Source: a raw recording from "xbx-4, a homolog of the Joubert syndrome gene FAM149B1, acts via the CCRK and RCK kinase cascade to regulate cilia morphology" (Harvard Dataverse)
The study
The authors examine XBX-4, the worm homolog of the Joubert syndrome protein FAM149B1, in sensory cilia of live wild-type and dyf-18 mutant worms. DYF-18 is the worm CCRK kinase.

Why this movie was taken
It is one of many recordings made for kymographs and particle velocity measurements in amphid, phasmid and AWA cilia. All deposited recordings are included, also those filed as not moving or discarded, so movement should not be assumed. This one is a dyf-18 mutant head, imaged at the amphid cilia. Grey is XBX-4::GFP, expressed from the xbx-4 promoter (promoter and tag order inferred from the file name); dendrites and tissue autofluorescence may also appear. One panel, one focal plane, 512 x 512 px, 0.133 µm per pixel; 153 frames, 0.302 s apart, 0 to 45.9 s. Each frame averages three raw frames 100.7 ms apart. No stimulus is recorded; age, immobilisation and body orientation are unknown. Light smoothing, fixed contrast, gamma 0.5; bright spots may clip; no bleach correction. The stack was probably motion-aligned, so shifting black borders and whole-image jumps or rotations can be artefacts.

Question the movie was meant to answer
Where is XBX-4::GFP in dyf-18 mutant amphid cilia, and do any GFP particles move along them, in which direction and how fast?

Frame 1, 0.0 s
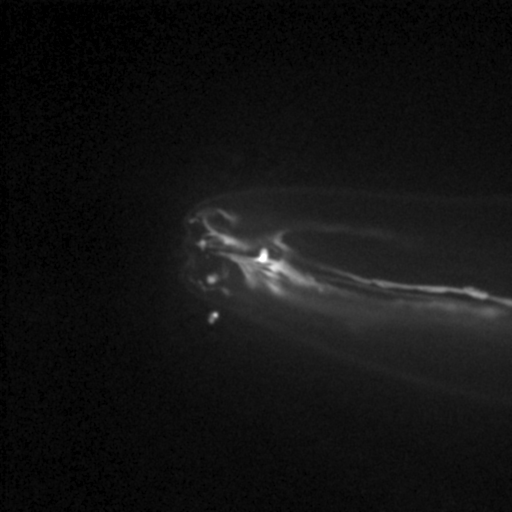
The system is the front end of a worm's head, where amphid sensory neurons send dendrites forward to the nose and each tips its dendrite with cilia. Most of these cilia bundle into a channel that opens to the outside, so they can taste the environment. From other work, intraflagellar transport (IFT) builds and maintains them: kinesin-II and OSM-3 carry cargo from base to tip, and dynein brings it back. DYF-18, a CCRK-family kinase, activates DYF-5, and loss of either lengthens cilia (PMC9391949); this animal lacks normal DYF-18. The experiment asks where XBX-4::GFP goes without it, and whether it still rides along cilia.

Here XBX-4::GFP fills long dendrites running in from the body, then becomes stronger in a fan of processes that converge toward the nose, probably dendrite endings and cilia entering the amphid channel. One compact, clipped accumulation lies roughly 9 to 10 µm behind the nose tip, on the edge of the fan, with a second, slightly dimmer patch about 2 µm behind it. They could be protein piled up in or near cilia, but without a base or IFT marker their compartment is uncertain. Smaller spots and curved strands at the nose probably belong to other ciliated endings, though autofluorescence is possible. So the protein reaches the ciliary region; whether any of it is transported cannot be judged from one frame.

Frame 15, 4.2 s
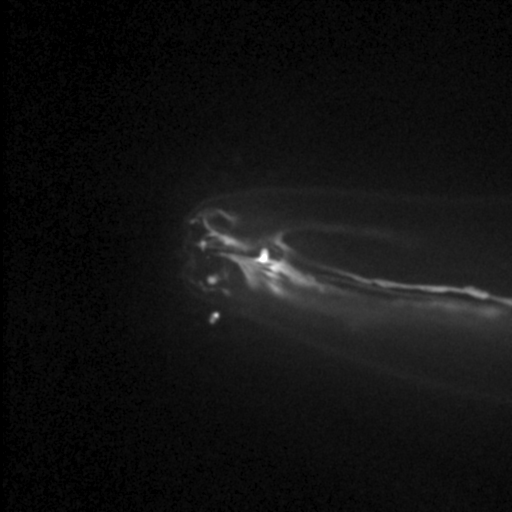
The amphid endings keep most of their XBX-4::GFP in place over these four seconds, but a faint part of it probably moves. The dense accumulation, the fan and the curved strands at the nose hold their shape. Within the fan, a small patch only about 4% brighter than its surroundings travels toward the nose from about 1 s, from roughly 6.8 µm to under 6 µm behind the front of the bundle, at about 0.25 to 0.35 µm/s. It is too faint to see by eye in single frames.

In wild-type amphid cilia, other work puts most IFT at roughly 0.5 to 1.2 µm/s, so this would be slow. The patch runs along a process and toward its distal end, as anterograde cargo would, although one faint track is weak evidence. The dense accumulation itself is not travelling; it is probably a retained pool, although molecules could enter and leave it in balance.

One refinement: the paired spot lies at or just outside the head's edge, so it may be surface material rather than a ciliated ending.

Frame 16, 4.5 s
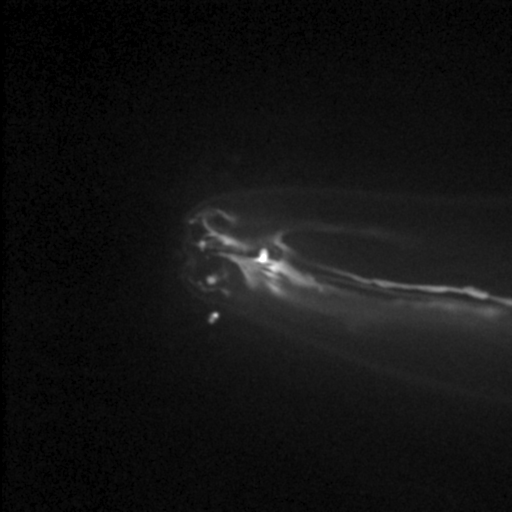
The amphid endings did not visibly redistribute XBX-4::GFP over this 0.3 s. The dense accumulation, the fan of processes behind it, the dendrites and the nose strands keep the same form and relative brightness. The spots near the nose shift by about one pixel, but the accumulation and the paired spot at the head's edge shift along with them. That is slight head movement or image alignment, not cargo moving along a cilium.

The interval is also too short to test transport. At the wild-type IFT speeds mentioned earlier, a particle would advance only about 0.15 to 0.36 µm, roughly one to three pixels and near the optical resolution limit. The stillness fits a retained pool of XBX-4 but adds little against slow or faint IFT in this dyf-18 mutant; that needs a particle followed over many frames.

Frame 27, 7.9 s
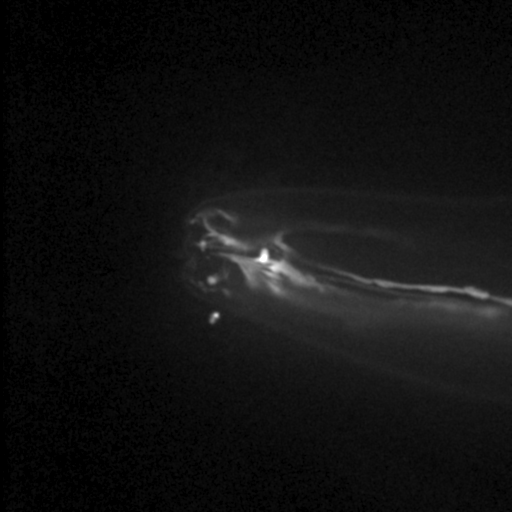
The amphid neurons hold most of their XBX-4::GFP in place over these 3.4 s, while a faint part probably keeps advancing. Within the fan, a patch about 5% above its surroundings moves toward the nose from 5.7 s, from about 5 to 4.5 µm behind the front of the bundle, at about 0.25 µm/s. It lies close to the line of the track seen earlier and may be the same cargo, though a small head shift at 5 to 6.3 s, which then reverses, interrupts the view.

The dendrite adds something else: its brighter, thicker stretch well behind the nose stays put. Vesicles carried along dendrites by motors typically move at around 1 µm/s and would have gone some 3 µm, so this is probably a local swelling or overlapping dendrites filled with protein, not a packet on its way to the cilia.

The dense accumulation also persists, which favours retention or balanced exchange, although clipping could hide modest gain or loss. Slow movement in the fan beside a still pool suggests that only a small fraction of XBX-4 travels at any moment. Neither behaviour can be blamed on losing DYF-18 without a wild-type comparison.

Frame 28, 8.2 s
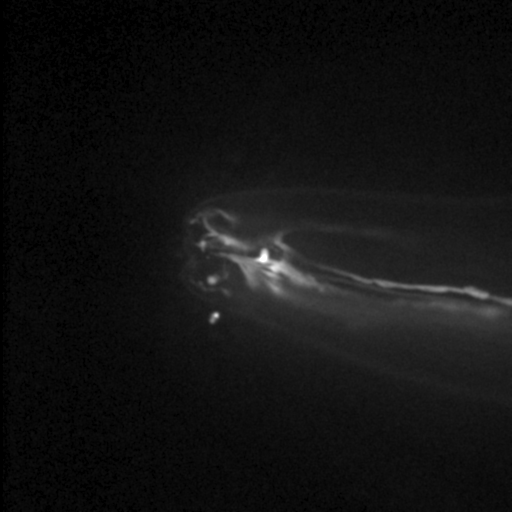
The amphid neurons show no visible redistribution of XBX-4::GFP over this 0.3 s. The dense accumulation, the fan of processes behind it, the dendrite swelling and the nose endings all keep their place and form, and the head itself barely moves. The haze around the animal brightens very slightly, but it does so even outside the worm, so it is not protein released or newly delivered by the cilia.

With the head this still, a bright particle leaving the accumulation might have begun to separate from it, yet even at wild-type IFT speed it would have gone no more than about 0.4 µm, too little to resolve cleanly. The interval therefore agrees with a retained pool, without telling us whether single XBX-4 molecules exchange with it or whether losing DYF-18 holds them there.

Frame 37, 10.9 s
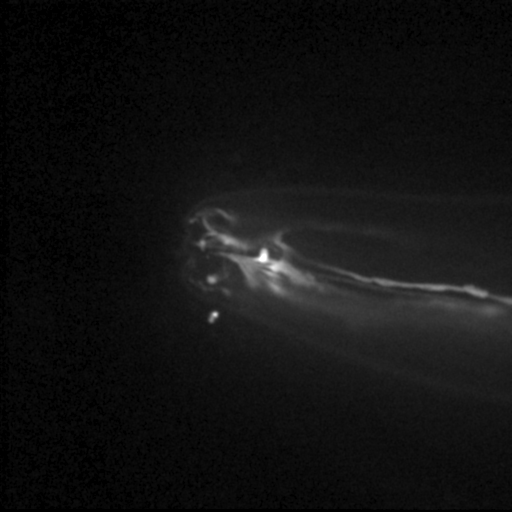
The amphid neurons keep their overall XBX-4::GFP pattern over these 2.7 s, while a faint part of it again moves forward within the fan. The slightly brighter patch advances toward the nose by about 0.8 µm, from roughly 4.4 to 3.6 µm behind the front of the bundle, so about 0.3 µm/s. That is below the usual wild-type IFT range, but other work finds kinesin-II moving at only about 0.1 to 0.35 µm/s while it crosses the transition zone (PMC11043347), so a slow motor or pausing cargo would fit.

Brightness is also drifting, in opposite directions in different places. Since the start, the dendrite swelling has lost about 12% and the fan 6%, while the foremost dendrite has gained about 9% and the spot at the head's edge 15%. Photobleaching would dim them all and delivery would not brighten a spot outside the head, so the focal plane is probably drifting slowly.

The main dendrite's continuous signal suggests a diffuse XBX-4 pool along its length. Diffusing molecules at steady state look still, so a constant pattern means no net redistribution, not that each molecule is fixed. Photobleaching recovery would separate retention from exchange.

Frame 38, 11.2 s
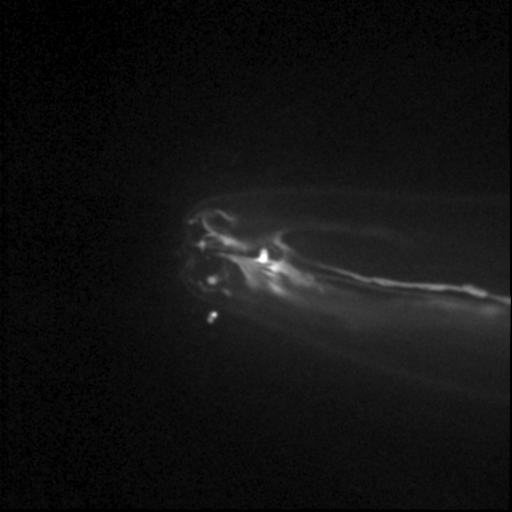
The worm's head begins a slight backward twitch over this 0.3 s, while the amphid neurons keep XBX-4::GFP where it was. The dense accumulation, the fan of processes, the nose strands and the dendrite swelling keep their spacing to within about a pixel, so nothing separates from the pool as a particle. As before, so short a step cannot test transport at IFT speeds.

A thin blank border shows that alignment moved the image to hold the head in register, and the paired spot at the head's edge moves by about 0.1 µm in the matching direction. The spot therefore stays nearly still on the slide while the dendrites, fan and nose pull back together by about 0.1 µm. That favours material outside the animal rather than a cilium, and makes the spot a useful fixed mark for judging real head movement.

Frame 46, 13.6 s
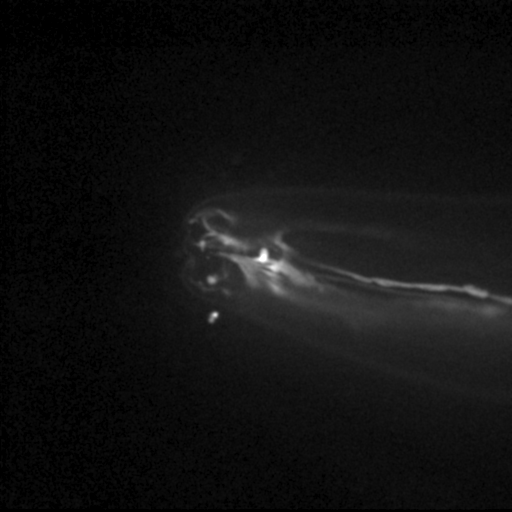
The worm's head twitches and relaxes over these 2.4 s, while the amphid neurons keep their XBX-4::GFP pools. Measured against the spot just outside the head, the fan and nose pull back by about 0.3 µm by 11.8 s and return by 13.6 s, with the dendrite swinging slightly across its length. This is probably residual muscle activity in an incompletely immobilised worm, and it explains shifts that might otherwise look like transport.

Within the fan, the faint forward track seems to continue through the twitch, near 3.5 µm behind the front of the bundle, at a slower 0.15 to 0.2 µm/s. The movement makes this stretch less certain.

The main dendrite keeps its swelling and uneven thickness, and no bright packet or gap travels along it. A vesicle carried at about 1 µm/s would have moved some 2.4 µm, so this supports a local swelling or overlapping dendrites, although faint carriers could be lost in the continuous signal. The dense accumulation has outlasted the time in which wild-type IFT would cover 7 to 16 µm, which favours retention or balanced exchange.

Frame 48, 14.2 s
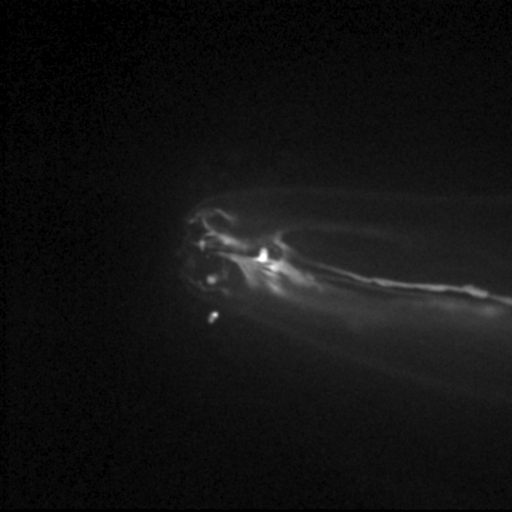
The amphid neurons did not visibly redistribute XBX-4::GFP over these 0.6 s. The dense accumulation, the fan of processes, the nose strands and the dendrite swelling all keep their place and form, and no particle separates from the pool or moves along a process. The main change is a faint rise in haze that extends well beyond the animal, as it did around 8 s, so it is background light rather than XBX-4 released or delivered by the neurons.

At wild-type IFT speeds a particle would have advanced about 0.3 to 0.7 µm, only just resolvable if it were bright and alone. The head is nearly still, so a large part of the pool moving off together would probably show, and none does. That agrees with retention or balanced exchange, but it cannot rule out faint cargo or tie the stillness to the loss of DYF-18.

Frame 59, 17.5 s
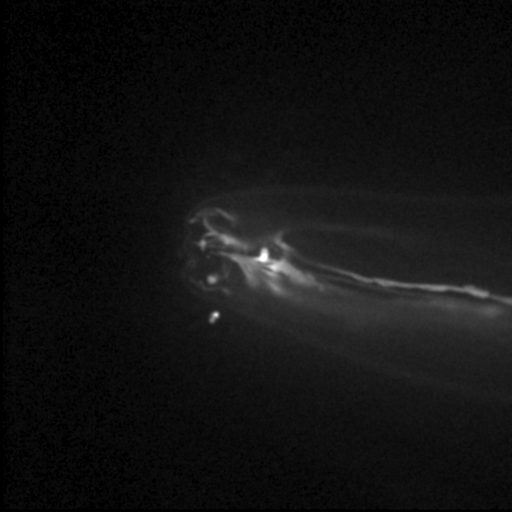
The amphid neurons keep their main XBX-4::GFP pools in place over these 3.3 s, with weak signs of slow forward movement in the fan. One faint patch creeps from about 7.2 to 6.7 µm behind the front of the bundle and another continues from about 3.2 to 2.7 µm, both near 0.15 µm/s and both toward the nose. Two patches at different places suggest repeated departures rather than a single event. Cargo at wild-type IFT speeds would have gone 1.7 to 4 µm, and none is seen. The dense accumulation and dendrite swelling stay put apart from a shared shift of about one pixel.

Position offers a clue to the stable pool. In other work, amphid channel cilia are roughly 7 to 8 µm long and reach close to the nose, so their bases should lie near this accumulation, some 9 to 10 µm behind the tip. The pool is therefore probably at the ciliary bases or the dendrite endings just behind them, where proteins wait before entering cilia. Head orientation makes this tentative, and so does the mutation, because losing DYF-18 lengthens cilia (PMC9391949). A transition-zone marker would settle it.

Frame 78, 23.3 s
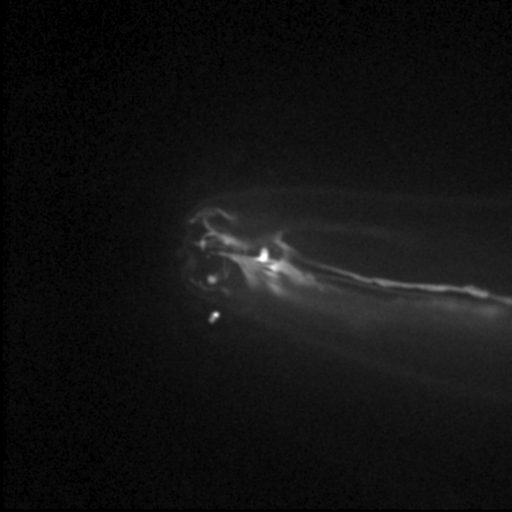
The amphid endings now give the clearest sign that some XBX-4 is carried forward. From about 19 s a narrow patch, roughly 4 to 5% brighter than the fan around it, moves steadily toward the nose from about 6.3 to 4.9 µm behind the front of the bundle, at 0.3 to 0.4 µm/s. The head is still during this time, so head movement cannot explain it. A slow focus drift could shift the apparent bright point along a tilted process, but a narrow patch starting again where earlier ones began fits discrete cargo better. No backward track stands out. Cargo at wild-type IFT speeds would have covered 2.9 to 7 µm, so this is slow.

The dense accumulation stays in place. The thin strand running from it toward the nose measures about 6 µm, a little under the known length of a channel cilium, so it probably includes the channel bundle. It is much weaker than the accumulation, which fits limited entry or retention at the base, though tilt out of focus could also dim it.

The fan and swelling dim by a further 4 to 7% while the spot outside the head brightens, so this is continuing focus drift, not loss of protein. No effect can be assigned to losing DYF-18 without wild type.

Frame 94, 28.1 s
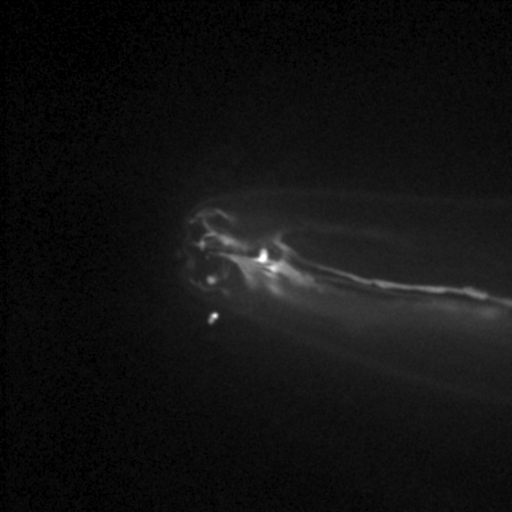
The amphid neurons keep their main XBX-4::GFP pools over these 4.8 s, while the faint forward patch goes on through the fan. It advances from about 4.9 to 4.0 µm behind the front of the bundle by 26 s, at about 0.3 µm/s, and then cannot be separated from the brighter merged processes. Together with its earlier path it has moved more than 2 µm in one direction, which is too far for a pixel-sized shift and fits slow anterograde cargo. Near 28 s the dendrite shifts sideways by about 0.2 µm against the nose, so the head is starting another small bend.

Brightness does not hold. Since the start the fan has lost about 16% and the dendrite swelling 28%, while the spot outside the head has gained about 35%. Bleaching cannot brighten anything, so most of this reports focal drift. It means that the amount of XBX-4 in each process cannot be compared between early and late frames, and that slow gain or loss in the pools would be hidden.

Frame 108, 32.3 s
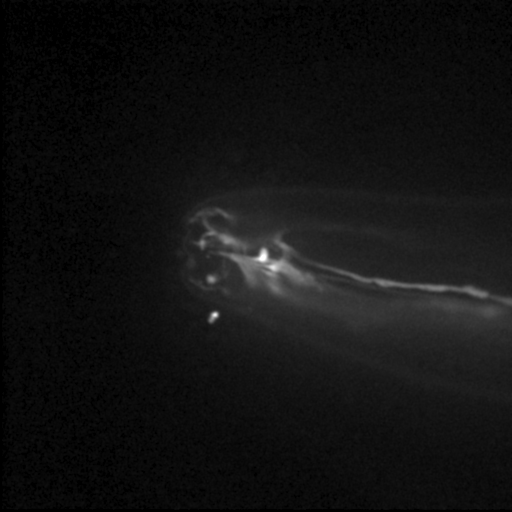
The worm's head bends slightly and straightens over these 4.2 s, while the amphid neurons keep their main XBX-4::GFP pools. The nose and the dendrite move in opposite directions across the head, by about 0.3 µm relative to each other near 29 s, and come back by about 31 s. The dendrite's swelling and notch keep their spacing throughout. No moving patch can be separated in the fan during this time, partly because the bend disturbs it.

The accumulation's persistence for 32 s says something about how it is held. Freely diffusing cytosolic proteins generally spread over a micrometre in well under a second, so an open, unbound concentration should have flattened. XBX-4 is therefore probably bound or confined there, perhaps at ciliary bases, unless the spot is simply a thicker or overlapping volume filled with diffusing protein. Binding would still permit exchange, and a small mobile fraction could leave from it. Nothing here shows an effect of losing DYF-18.

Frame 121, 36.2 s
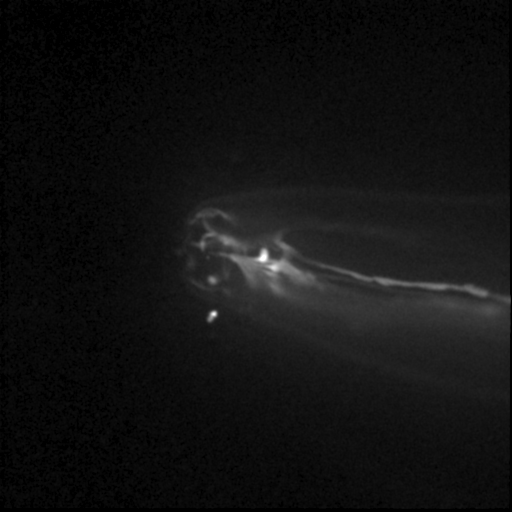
The amphid fan again shows slow forward movement of XBX-4::GFP over these 3.9 s. From about 33 s a faint patch moves toward the nose from roughly 6.8 to 5.8 µm behind the front of the bundle, at about 0.3 µm/s. It starts near the same place as the earlier patches, which suggests that cargo leaves repeatedly from the rear of these processes, where cilia probably begin. Wild-type IFT would have carried cargo about 2 to 4.7 µm. Along the main dendrite, the swelling, the notch and the thinner strand alongside keep the same spacing, so these are probably lasting features of dendrite shape or overlap rather than cargo.

The head also pulls back near the end of the interval. Measured against the spot outside the animal, which stays still on the slide, the fan and dendrite retreat by about 0.2 µm and the small nose endings by about 0.35 to 0.4 µm. The nose therefore flexes more than the head behind it, as in the twitch near 11 to 13 s, and this is probably residual muscle activity rather than transport.

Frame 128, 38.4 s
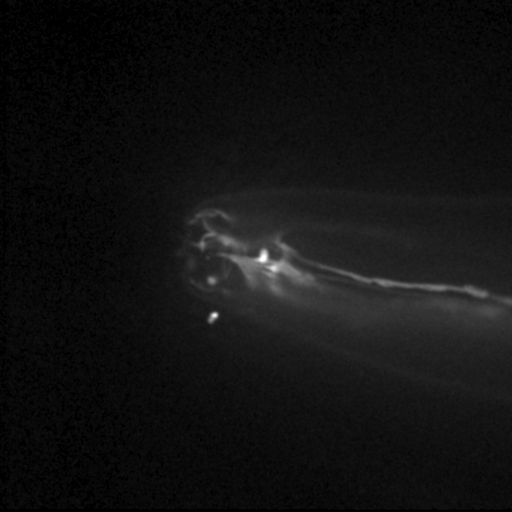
The worm's nose relaxes forward over these 2.2 s, undoing most of the pull-back of the previous seconds, while the amphid neurons keep their main XBX-4::GFP pools. The dense accumulation stays within about one pixel of its place relative to the fan, so the pool as a whole drifts at less than roughly 0.06 µm/s. That fits material bound or confined near the probable ciliary bases rather than a large cargo train creeping forward.

In the fan, a faint patch probably continues toward the nose, from about 6 to 5.1 µm behind the front of the bundle, at 0.2 to 0.35 µm/s. It follows on from the track that began near 33 s, but the head is moving, so this part is less secure. Wild-type IFT would have carried a particle about 1.1 to 2.6 µm. The dendrite's swelling and notch keep their spacing, so no bright packet moves toward or away from the cilia there, and without a wild-type comparison the slow speed cannot be assigned to losing DYF-18.

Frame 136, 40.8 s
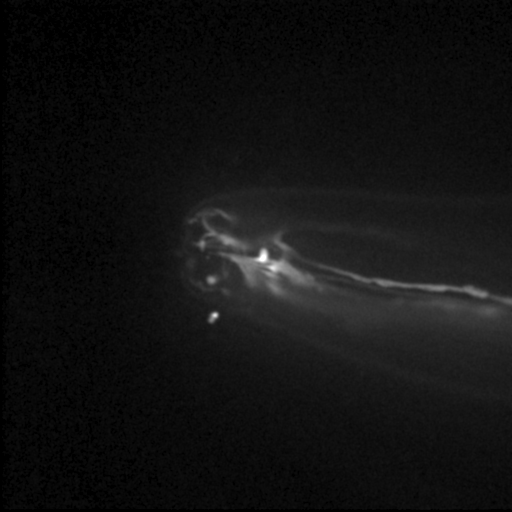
The amphid neurons keep XBX-4::GFP where it was for most of these 2.4 s, and then the plane of focus shifts abruptly. By 40.5 s the fan had slowly lost about 24% of its starting brightness and the dendrite swelling 37%, while the spot outside the head had gained about 43%. In the last 0.3 s all three begin to reverse together: the fan and swelling brighten by about a tenth to a fifth, and the spot fades by about 14%.

Such a change cannot be delivery of XBX-4, because distant structures change at once and the spot is not part of the animal. The front of the probable channel bundle stays at the same place, so no signal extends toward the nose. The dense accumulation and the dendrite hold position, and the head is nearly still. This supports the view that the slow fading up to now came mostly from focus, and that tilt can make a process look poorer in XBX-4 than it is.

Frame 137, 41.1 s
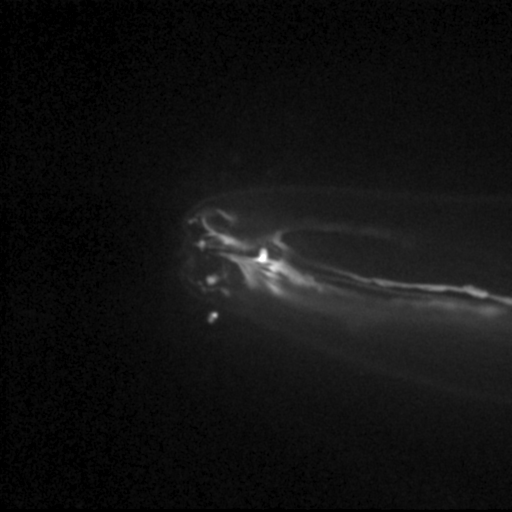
The amphid processes come back into their original focus over this 0.3 s, while the neurons keep their XBX-4::GFP in place. The arched process behind the accumulation, the thinner strand beside the main dendrite and the streaks within the fan become clearer, and the foremost stretch of the main dendrite fades. The fan, the swelling and the nearby rod-like nose ending return to within about 4% of their brightness at the start of the recording. The accumulation and the dendrite swelling stay within about a pixel.

Transport cannot explain this: the arch brightens along more than 10 µm at once, which would need over 30 µm/s. The spot outside the worm fades in the same step, so the microscope's focus probably moved rather than the head tilting.

The recovery has a useful consequence. Because most structures regain nearly all their starting signal, photobleaching over 41 s must be slight, and the slow fading was not a loss of XBX-4 from dendrites or cilia. Brightness differences among the fan's processes partly reflect depth, not only how much XBX-4 each holds.

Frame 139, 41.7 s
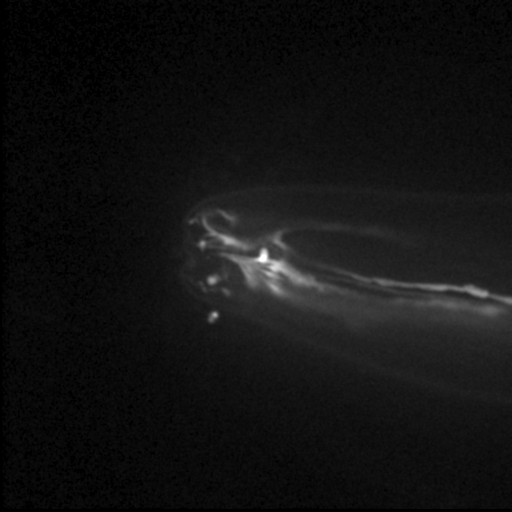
The amphid neurons keep XBX-4::GFP where it was over these 0.6 s, and the focal plane holds near the depth it reached at 41.1 s. The arched process, the thinner strand beside the main dendrite and the streaks within the fan stay about as clear as they became then, with no front of signal travelling along them. That fits a focus change that has settled, rather than continuing delivery of protein into those processes.

The dense accumulation and dendrite swelling stay within about a pixel, and no particle separates from the pool or advances along the probable channel bundle. Wild-type IFT would have covered only about 0.3 to 0.7 µm, and the slow movement seen earlier in the fan only about 0.2 µm, so this is a weak test of transport.

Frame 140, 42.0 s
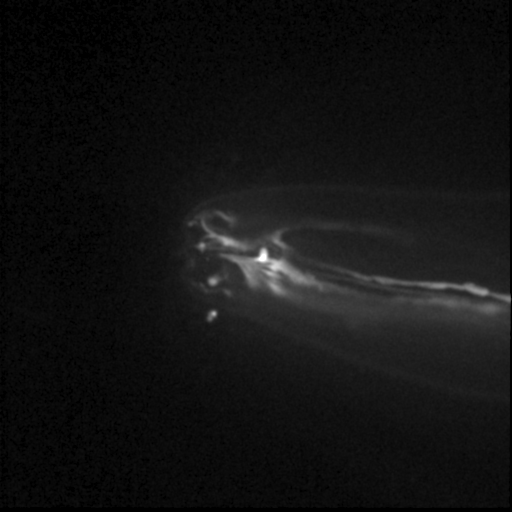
The worm's head twitches over this 0.3 s, while the amphid neurons keep their XBX-4::GFP in place. Measured against the spot outside the animal, which stays still on the slide, the small nose endings jump backward and sideways by about 0.4 µm, while the fan and the dendrite pull back by about 0.2 to 0.3 µm. The dendrite, its swelling and the thinner strand alongside keep their spacing and move together, so this is movement of the whole tissue and not cargo.

The nose again moves more than the tissue behind it, as it did at about 11.8 and 36.2 s, which fits a small local flexing by muscles that are not fully immobilised. A changed blank border shows that alignment then moved the image to follow the head.

The dense accumulation stays put within the head and no particle separates from it, but the step is too short to test IFT.

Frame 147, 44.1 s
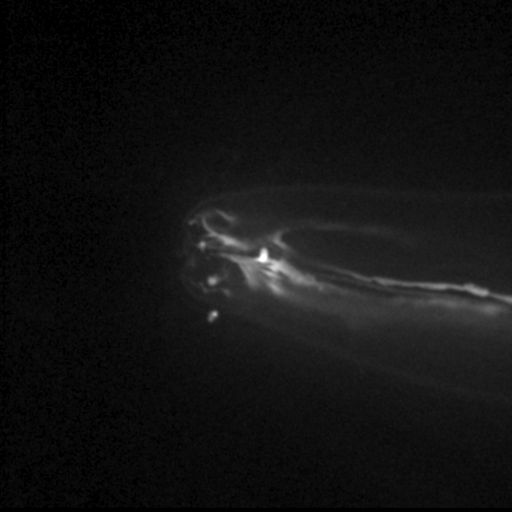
The worm's nose completes most of a twitch over these 2.1 s, while the amphid neurons show no net redistribution of XBX-4::GFP. The movement that began at 42.0 s peaks near 42.6 s, when the small nose endings are displaced by about 0.7 µm and the fan by about 0.35 µm against the still spot outside the head. By 44.1 s they have eased back to about 0.3 and 0.15 µm. This is the largest of several such twitches, which probably reflect residual muscle activity. The fan and swelling keep their brightness after the focus change at 41.1 s, so the plane has not drifted back.

The dense accumulation stays in place beside the fan of processes, and the dendrite's swelling and notch keep their spacing. Wild-type IFT would have carried cargo about 1 to 2.5 µm, yet no particle can be followed along the probable channel bundle, and the twitch would hide the slow, faint patches seen earlier in the fan. The pool at the probable ciliary bases has now lasted 44 s, which still fits retention or balanced exchange.

